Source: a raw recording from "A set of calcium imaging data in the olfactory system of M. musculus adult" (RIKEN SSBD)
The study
In vivo two-photon GCaMP imaging (variant not recorded) of the adult mouse olfactory system, from sensory neurons to mitral/tufted cells, comparing activity during different nasal airflows and during odors at several dilutions.

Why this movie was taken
It is one of a series with amyl acetate and valeraldehyde mixtures under periodic or continuous airflow. Here the label suggests mixture 'AAval' at 1:100000 (proportions unknown) with periodic airflow, one artificial sniff per 0.6 s. The target is mitral/tufted cells in the olfactory bulb, probably dendrites in glomeruli (inferred). Both panels show the same 509 x 24 µm strip, 0.66 µm per pixel. Top: fluorescence in gray, brighter with more calcium. Bottom: dF/F against the mean of 41-46 s; black no change, red +30%, yellow +80%, white +150% or more, blue -25%, cyan -50%. The 188 frames, 0.106 s apart, each average 3 scans and cover 41.0-60.8 s of a 315 s recording. Odor times are not recorded; the first of six presentations is inferred to start at about 48 s. Smoothing and averaging limit fine detail; motion and bleaching are not corrected. The recording was not chosen for its content and may be uneventful.

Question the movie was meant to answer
Does mitral/tufted calcium signal change around the presumed odor time under periodic airflow, and if so where, when and in which direction?

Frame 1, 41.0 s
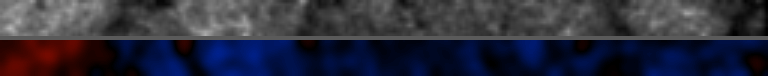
Mitral and tufted cells, the output neurons of the olfactory bulb, are the likely source of the GCaMP signal here. Each typically sends one apical dendrite into a single glomerulus, where sensory axons sharing one odorant receptor release glutamate. The resulting depolarization admits calcium, while periglomerular and short-axon cells shape or suppress the response. Three bright patches roughly 70-100 µm wide fit glomerular dendritic tufts (median effective diameter about 78 µm in other work [PMC12686850]). The dimmer stretches between them are divided by dark seams and may hold glomeruli too, though the strip is too narrow to outline whole ones.

Air pulled through the nose every 0.6 s should deliver odor in pulses, and in other work airflow alone excites sensory neurons, partly through mechanosensation [PMC7378796]. The experiment asks whether a dilute odor mixture adds excitation or inhibition to that rhythm, and in which glomeruli.

The presumed odor is still about 7 s away, so this is ongoing activity. The tufts in the patch at one end of the strip hold calcium about 10% above their own 41-46 s mean, whereas most other tufts sit 5-10% below theirs. This unevenness suggests that neighboring glomeruli fluctuate separately, probably through sniff-driven or spontaneous input. A single frame cannot separate these, and a small tissue shift could contribute.

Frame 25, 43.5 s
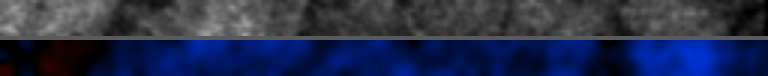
Mitral and tufted tufts appear to follow the artificial sniff, each glomerulus with its own timing. Calcium in most of the strip rose by 41.4 s, fell below its mean by 42.3 s, recovered by 43.1 s and is low again now. The swings reach roughly 25-40% in the second bright patch. Aligned to a 0.6 s cycle, the sampled moments fall into a consistent order: the second patch peaks first, the patches toward the far end follow about 0.1 s later, and the first patch is high when the others are low.

This refines the earlier note: the unevenness at 41.0 s is better explained as different phases of a shared rhythm than as separate fluctuations. Pulsed airflow probably drives sensory input, with glomerular inhibition perhaps delaying or inverting the response in some tufts. Bright details stay roughly in place, so tissue motion is unlikely to explain all of it. Odor effects must exceed or reshape this rhythm.

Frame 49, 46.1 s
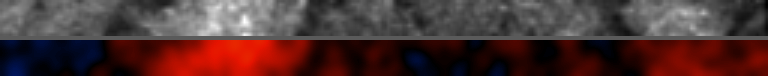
Mitral and tufted cells keep following the artificial sniff, so the second patch's present high, about 25-30% above its mean, is a rhythmic peak rather than an early odor response. Calcium there rose by 44.4 s, passed through a full trough at 44.7 s, was high again at 44.8-44.9 s, fell to about -30% at 45.2 s and recovered by 45.6 s. Folded onto a 0.6 s cycle, these samples form one wave that climbs in about 0.2 s and falls over about 0.3 s. The far-end tufts again trail by about 0.1 s, and the first patch is again highest when the second is low.

This supports the earlier phase reading. Sensory axons probably release glutamate in bursts with each air pulse, while calcium clearance, perhaps aided by periglomerular inhibition, resets the tufts. A rise faster than the fall suits that sequence, though a small sniff-locked focus shift cannot be excluded. Any odor response must break this pattern, not merely reach a similar peak.

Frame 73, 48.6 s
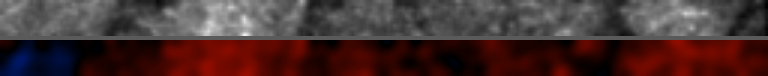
Mitral and tufted cells are still following the artificial sniff, and nothing here yet requires an odor response, even though the presumed onset at about 48 s has passed. Folded onto the 0.6 s cycle, calcium in the second patch is near -25% at 46.5 s, near its mean at 47.8 s, raised at 47.4 and 48.6 s and low at 46.9 and 48.2 s. Its tallest cycle yet reaches about +35% at 48.0 s, but comes on schedule and only slightly exceeds the +33% of 44.3 s, and the far-end tufts do not grow with it. Those tufts again lag, being strong at 47.4 s and still low at 47.8 s when the second patch has recovered. The first patch remains roughly opposite.

The rise takes about 0.2 s, faster than the fall, which fits burst-like glutamate release from sensory axons followed by calcium clearance. All the cycles up to 48.6 s fall within the pre-odor rhythm: either odor has not reached the epithelium, or this dilution adds too little drive to detect yet.

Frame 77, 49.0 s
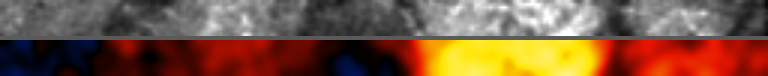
One glomerular territory now breaks from the sniff rhythm, probably because odor has reached its receptor-matched sensory neurons. Between the second and far-end patches, a stretch about 120 µm wide goes from roughly -15% at 48.8 s to +15% at 48.9 s and +80-90% now, well above the earlier swings. Its tufts led this time, rising while those neighbors were still below their means. The neighbors then rose, the second patch to about +15% and the far-end patch to +30%; the first patch is close to its mean.

Sensory axons there probably released a strong glutamate burst, depolarizing mitral and tufted dendrites. The sharp borders and the near-baseline tissue next door argue against a focus shift. The far-end patch already exceeds every earlier sniff peak (at most about +23%) and does so early in its cycle, so it is probably recruited too, more weakly.

The stretch is wider than most single glomeruli (median effective diameter about 78 µm in other work [PMC12686850]) and has a narrow cleft near its middle, so two adjoining glomeruli are more likely than one. The response also favors late odor arrival over undetectable drive, though only repetition can confirm it.

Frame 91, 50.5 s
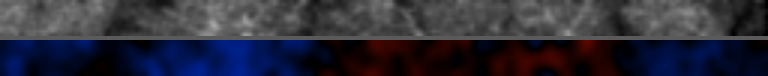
Odor drive in the responding glomerular territory comes in two equal pulses and then stops. Calcium in its mitral/tufted tufts reaches about +120% at 49.2-49.3 s, sags to about +45% at 49.5 s, climbs back to +120% by 49.8 s, then falls through +50% (50.0 s) to a shoulder near +20% (50.2-50.4 s) and baseline now. Each pulse presumably renews glutamate release, with incomplete calcium clearance between them raising the floor. The spacing matches one sniff, but the same tufts also give two peaks under continuous airflow in a companion recording, so pulsed odor supply or circuit dynamics may set it. No third peak appears, so odor probably ended, though adaptation or presynaptic inhibition could contribute.

Two other patches join in. The far-end tufts peak in step, at +43% and +41%, about twice their sniff highs. The first patch, usually opposite in phase, loses its troughs and stays about 5-15% above its mean from 49.2 to 50.1 s, a weak but sustained rise. Both recur in the companions, and the tissue nearer the active territory stays dark, so scattered light is an unlikely cause.

The second patch simply keeps its rhythm. The neuropil bordering the active territory misses its sniff high at 49.8 s, then rebounds to about +15%, possibly reflecting lateral inhibition, but the companions do not repeat the missed high.

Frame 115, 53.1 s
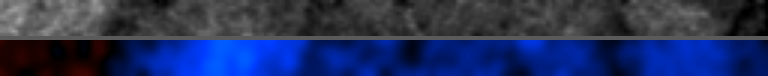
The output-neuron tufts have settled back into the sniff rhythm, and no new odor burst appears. The territory that responded earlier now swings only between about +5-8% (51.1 and 52.2 s) and -10 to -15% (51.4, 51.8 and 53.1 s), the same small cycle it showed before odor. This strengthens the idea that odor left the nose, though lasting adaptation to odor still present is not excluded.

The second patch's rise to about +30% at 52.6 s and fall to -30% now probably reflect one ordinary cycle. Both fit the pre-odor phase order, and the first patch again runs roughly opposite. Pulsed sensory glutamate release followed by calcium clearance is enough to explain them.

Two modest after-effects are possible. At 50.9-51.0 s, its expected peak, the second patch reached only about +4%, its lowest crest so far. The first patch's crests at 50.6 and 51.3 s only reach its mean, instead of the usual +5-15%, and stay small afterward. Lingering lateral inhibition or reduced sensory release could blunt these cycles, but so could sniff-to-sniff variability.

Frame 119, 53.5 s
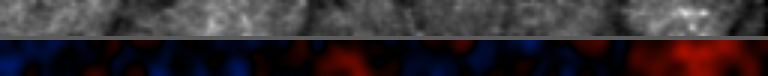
Mitral and tufted tufts go through most of one artificial-sniff cycle, confirming that the glomeruli swing in sequence. The second patch leaps from about -30% to +12% within 0.1 s, peaks near +25% at 53.3 s and returns to its mean by 53.5 s. The far-end patch crosses its mean one frame later, peaks near +15% at 53.4 s and is still raised. The first patch dips to about -10% meanwhile. The odor-responsive territory reaches only about +7%, so no odor burst has returned.

Different delays in sensory glutamate release could set this order; in other work, glutamate onset in mitral/tufted dendrites differs among glomeruli and the calcium order follows it [PMC8059884]. Local inhibition could also contribute. The speed alone does not point away from calcium: the odor-driven tufts gained up to 67% and lost up to 43% of resting signal per frame, with the same indicator. Dendritic details brighten and dim in place, without a clear loss of sharpness relative to their brightness, so a small sniff-locked focus shift is possible but not needed.

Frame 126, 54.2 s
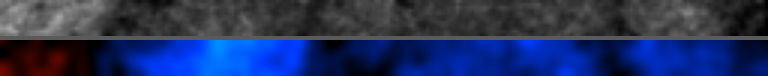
Mitral and tufted cells complete another rhythmic cycle, with no renewed odor drive. The second patch's tufts fall to about -23% by 53.6 s, jump to +10% at 53.8 s, then decline stepwise to nearly -35%. That peak comes about 0.5-0.6 s after the one at 53.3 s, as the artificial sniff predicts, but is less than half as high, while this trough is deeper. Unequal cycles now look ordinary, which weakens the case for lingering inhibition behind the blunted peak at 51.0 s. The odor-responsive territory stays within about ±20%.

The far-end tufts are still below their mean when the second patch peaks, reach about +13% one frame later and stay raised one frame longer, so they lag through both rise and fall. The stepwise fall fits calcium clearance after a weak burst. Structures stay in place through the cycle and the first patch again moves oppositely, as a phase-shifted sniff response would, although a small focus shift is not excluded.

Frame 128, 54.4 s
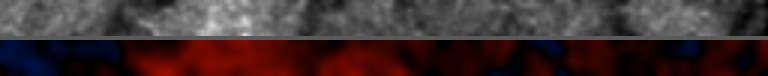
Mitral and tufted tufts start another sniff-locked upswing, still without renewed odor drive. The second patch recovers in two steps, from nearly -35% to about -10% and then to about +15%. This comes roughly 0.5-0.6 s after its previous upswing, as one sniff per 0.6 s predicts. The far-end tufts are still near -17% when the second patch is most of the way back to its mean and only now reach theirs, so they lag this rise too. The odor-responsive territory merely returns to about its mean.

The first patch is not a strict mirror image: it brightens to about +11% while the second is already recovering, then dips slightly below its mean. Separate glomerular timing explains this overlap more simply than a single focus shift, which would need the two patches to differ in depth profile. Dendritic details and the dark cell-sized outlines among them keep their places as the second patch brightens, so sniff-driven calcium entry is enough, with refocusing at most a minor addition.

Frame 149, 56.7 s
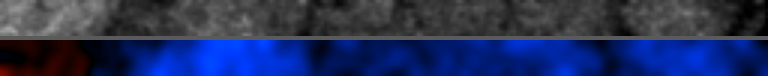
Mitral and tufted tufts run through about four more artificial-sniff cycles without a new odor burst. Calcium in the second patch crests at 54.6, 55.1, 55.7 and 56.4 s (about +15 to +30%, highest at 55.1 s) and falls to about -25 to -30% between crests and again now, all on the 0.6 s rhythm. The first patch runs roughly opposite.

The odor-responsive territory brightens to about +15% at 55.2 s, as it did in several sniffs before odor, and is back at its mean by 55.6 s. Sniff-driven input is enough to explain this. Likewise, the present drop across nearly all the tufts repeats the low at 53.1 s, six sniffs earlier, so it needs no new inhibition.

The far-end tufts reach about +25% at 54.7 s, their tallest crest outside the odor response, one frame after the second patch, and are still just above their mean at 54.8 s when the second patch is low. Only one cycle is enlarged, and the territory that led the odor response stays near +5%, so this is more likely an uneven sniff than returning odor. A rounded outline in the second patch, already present in the preceding frames, stands out as the tufts around it dim; it does not by itself indicate refocusing.

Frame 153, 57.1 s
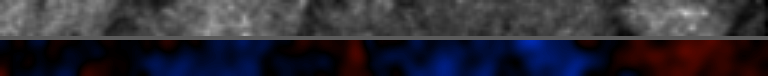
Mitral and tufted tufts run through another artificial-sniff cycle, closely repeating the one six sniffs earlier (53.1-53.5 s), again with no new odor burst. The second patch jumps from nearly -30% to about +10% in one 0.1 s frame, peaks near +20% at 56.9 s and is slightly below its mean now. The far-end tufts peak one frame later, near +17%, and are still raised. The first patch dips to about -12% in between. The odor-responsive territory barely reaches its mean and is now about 8% below it.

Such close repetition shows that the glomerular order is locked to the sniff, probably through different delays in sensory glutamate release. The far end's later peak is hard to explain by a single tissue shift, unless the patches differ in depth profile, and the second patch's quick fall is no faster in proportion than the fall of the odor-driven tufts at about 50 s. A focus contribution remains possible but is not required.

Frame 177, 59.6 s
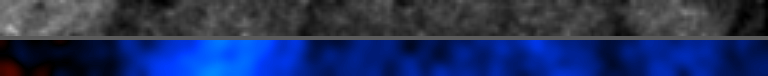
Mitral and tufted tufts stay locked to the artificial sniff, and no second odor burst appears about 9 s after the first one faded. The second patch is high at 57.5 s (about +25%), 58.7-58.8 and 59.2 s (+15-20%), and low at 58.4 s (about -25%) and now (about -30%). The two lows lie two sniffs apart, and the present one matches 45.2 s, before any odor, in phase and depth. The broad drop across most tufts is therefore a sniff trough, not new inhibition.

The odor-responsive territory reaches about +10% at 58.8 s, together with the far-end tufts, while at 59.2 s only the second patch remains clearly raised. 58.8 s shares its phase with the mild highs at 51.0, 52.2 and 55.2 s, so this territory probably has its own late sniff peak, trailing the second patch by roughly 0.06 s, perhaps set by delayed sensory input. Dendritic details dim in place during troughs without clearly losing relative sharpness, as a fall in calcium predicts.

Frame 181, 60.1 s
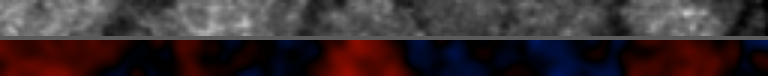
Mitral and tufted tufts pass through most of one more artificial-sniff cycle, with no odor burst. Calcium in the second patch climbs from about -30% through -5% to nearly +25% at 59.8 s, holds through 60.0 s, then falls to about its mean in one frame. This high comes about 0.6 s after the one at 59.2 s.

The neuropil just beyond the second patch, about 60 µm wide, rises later, to about +18% at 60.0 s, and is still raised now. The wider stretch beyond it, probably the odor-responsive territory, reaches only about +10% and is already slightly below its mean. This split suggests separate glomeruli with their own sniff responses, perhaps from differing sensory input or local inhibition.

The far-end tufts reach only about +9%, at 60.0 s with the neuropil, and hold it now. The first patch swings from about -12% to +9% just as the second drops. That is its quickest rise in the record but smaller than single-frame rises elsewhere in the strip, so a sniff response about half a cycle out of phase fits it as well as a focus shift does.

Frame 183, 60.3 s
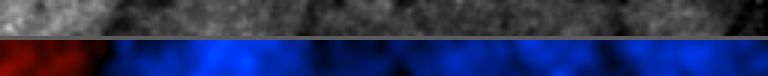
Mitral and tufted tufts fall into another artificial-sniff trough, with no odor burst in the interval. Calcium in the second patch drops from about its mean to -20% within 0.1 s and reaches about -25% now, 0.6-0.7 s after its low at 59.6 s. The odor-responsive territory sinks with it, to about -15 to -20%, a depth it also reached in ordinary cycles, so neither drop needs odor-evoked inhibition.

The far-end tufts go from about +7% through -9% to -20%, and the neuropil beside the second patch slips from about +10% to slightly below its mean. Staggered sensory input could explain these delays, with calcium clearance producing the later decline. The first patch stays near +10-12% through the others' fall. That sustained high is best read as its own late sniff peak, half a cycle from the second patch; tissue moving into focus is the alternative, but the tufts that dim do so in place without clear blurring.

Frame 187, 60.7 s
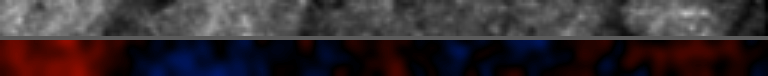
Mitral and tufted tufts approach the end of the record with another artificial-sniff cycle and no second odor burst. Calcium signal in the second patch leaps from about -25% to +13% in 0.1 s, peaks near +30% at 60.5 s, about 0.6 s after its last high, and is slightly below its mean now. The far-end tufts start from below their mean, peak a frame later at about +16% and stay slightly raised, while the odor-responsive territory reaches only about +7%.

The neuropil beside the second patch rises in the same frame as it this time, so its delay must often be shorter than one frame; its boundary with the odor-responsive territory still holds, supporting separate glomeruli. The first patch swings oppositely, from +10% to -8% and back to +13%, as it has done through most of the record.

Overall, only the excitation from about 48.9 to 50.4 s clearly exceeded this rhythm: strong in one territory, weaker at the far end and slight in the first patch. Sustained inhibition was not evident.

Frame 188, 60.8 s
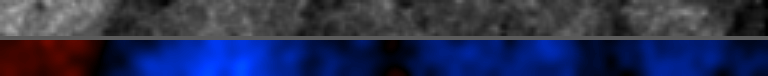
Mitral and tufted tufts drop together into one last artificial-sniff trough, 0.5-0.6 s after the low at 60.3 s. The second patch falls from slightly below its mean to about -25%, and the odor-responsive territory from near its mean to about -15%. The far-end tufts lose their late peak, going from about +5% to -15%. The first patch stays above its mean, though less than a frame ago. This nearly repeats 60.3 s in depth and pattern, so the broad drop needs no odor-evoked inhibition.

Calcium clearance after each sniff-driven burst is enough to explain it: losing about 20% in one frame is no faster in proportion than the fall of the odor-driven tufts at about 50 s. Dendritic details there and in the second patch dim in place without clear blurring, so a focus shift is not needed, although it is not excluded. The small stretch near its mean between the second patch and the odor-responsive territory again fits a glomerular border.

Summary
Mitral and tufted cells, the likely source of this GCaMP signal, receive glutamate from sensory axons in glomeruli, and the resulting depolarization raises dendritic calcium. From 41 to 48.8 s their tufts follow the artificial sniff. The second patch swings about ±25% every 0.6 s, the far-end tufts lag it by about 0.08 s, and the first patch runs half a cycle out of phase. The rhythm is absent from a companion recording of the same field under continuous airflow, so airflow pulses, not the animal's own breathing, drive it. Sniff-driven input probably explains it; a small airflow-locked focus shift is not excluded, but details dim without clear blurring.

At 48.9-49.0 s a territory about 120 µm wide, between the second and far-end patches, leaves this rhythm. Its calcium climbs to about +85% at 49.0 s and +120% at 49.2-49.3 s, dips to +45% at 49.5 s, returns to +120% at 49.8 s and is near baseline by 50.5 s. Odor pulses probably renewed glutamate release from receptor-matched axons. The far-end tufts join at about +40% in both peaks, and the first patch stays about 5-15% above its mean from 49.2 to 50.1 s. Thereafter the tufts show only sniff-sized cycles.

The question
Largely answered. Around the presumed odor time, calcium increases strongly in one sharply bordered territory, probably one large glomerulus or two adjoining ones, from about 48.9 to 50.4 s. It increases moderately at the far end and slightly in the first patch. The 49.0 s frame shows the start best: the territory is near +85%, the far end already at +30%, above any earlier sniff peak, and the first patch still near its mean. No sustained inhibition is evident: the broad drops at 54.2, 59.6 and 60.8 s are ordinary sniff troughs. One blunted second-patch peak at 51.0 s and slightly low first-patch crests just after odor could be brief after-effects. Odor times are unrecorded and this movie holds one event, but the same territories rise at the same time in the valeraldehyde-named mixture and under continuous airflow, which makes an odor response very likely.

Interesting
1. The territory with the largest odor response swings only about ±11% with airflow, while the second patch swings ±25% but gained nothing beyond its rhythm here. Airflow and odor sensitivity may differ between glomeruli. Sure of the contrast in this movie, less of the generality, because the second patch gained about 10% in both companions. Test: compare odor-free pulsed and continuous airflow with single odorants across repeats.

2. Neighboring patches peak at different sniff phases, the first opposite to the second, and the order is the same before and after odor. This could reflect input delays, different mixes of mitral and tufted dendrites, or periglomerular inhibition. Sure of the order, unsure of the cause; a focus shift confined to periodic airflow could still contribute. Test: add a calcium-insensitive red marker, image several depths and block local inhibition.

3. The odor response has two nearly equal peaks about 0.6 s apart, then fades within about 0.5 s. Because continuous airflow also gives two peaks, nasal air pulses are not required: the odor supply may be pulsed, or circuit dynamics may set the spacing. The peaks are clear; their cause is a guess. Test: measure odor at the nose, vary sniff rate and odor pulse rate separately, and image glutamate release alongside calcium.

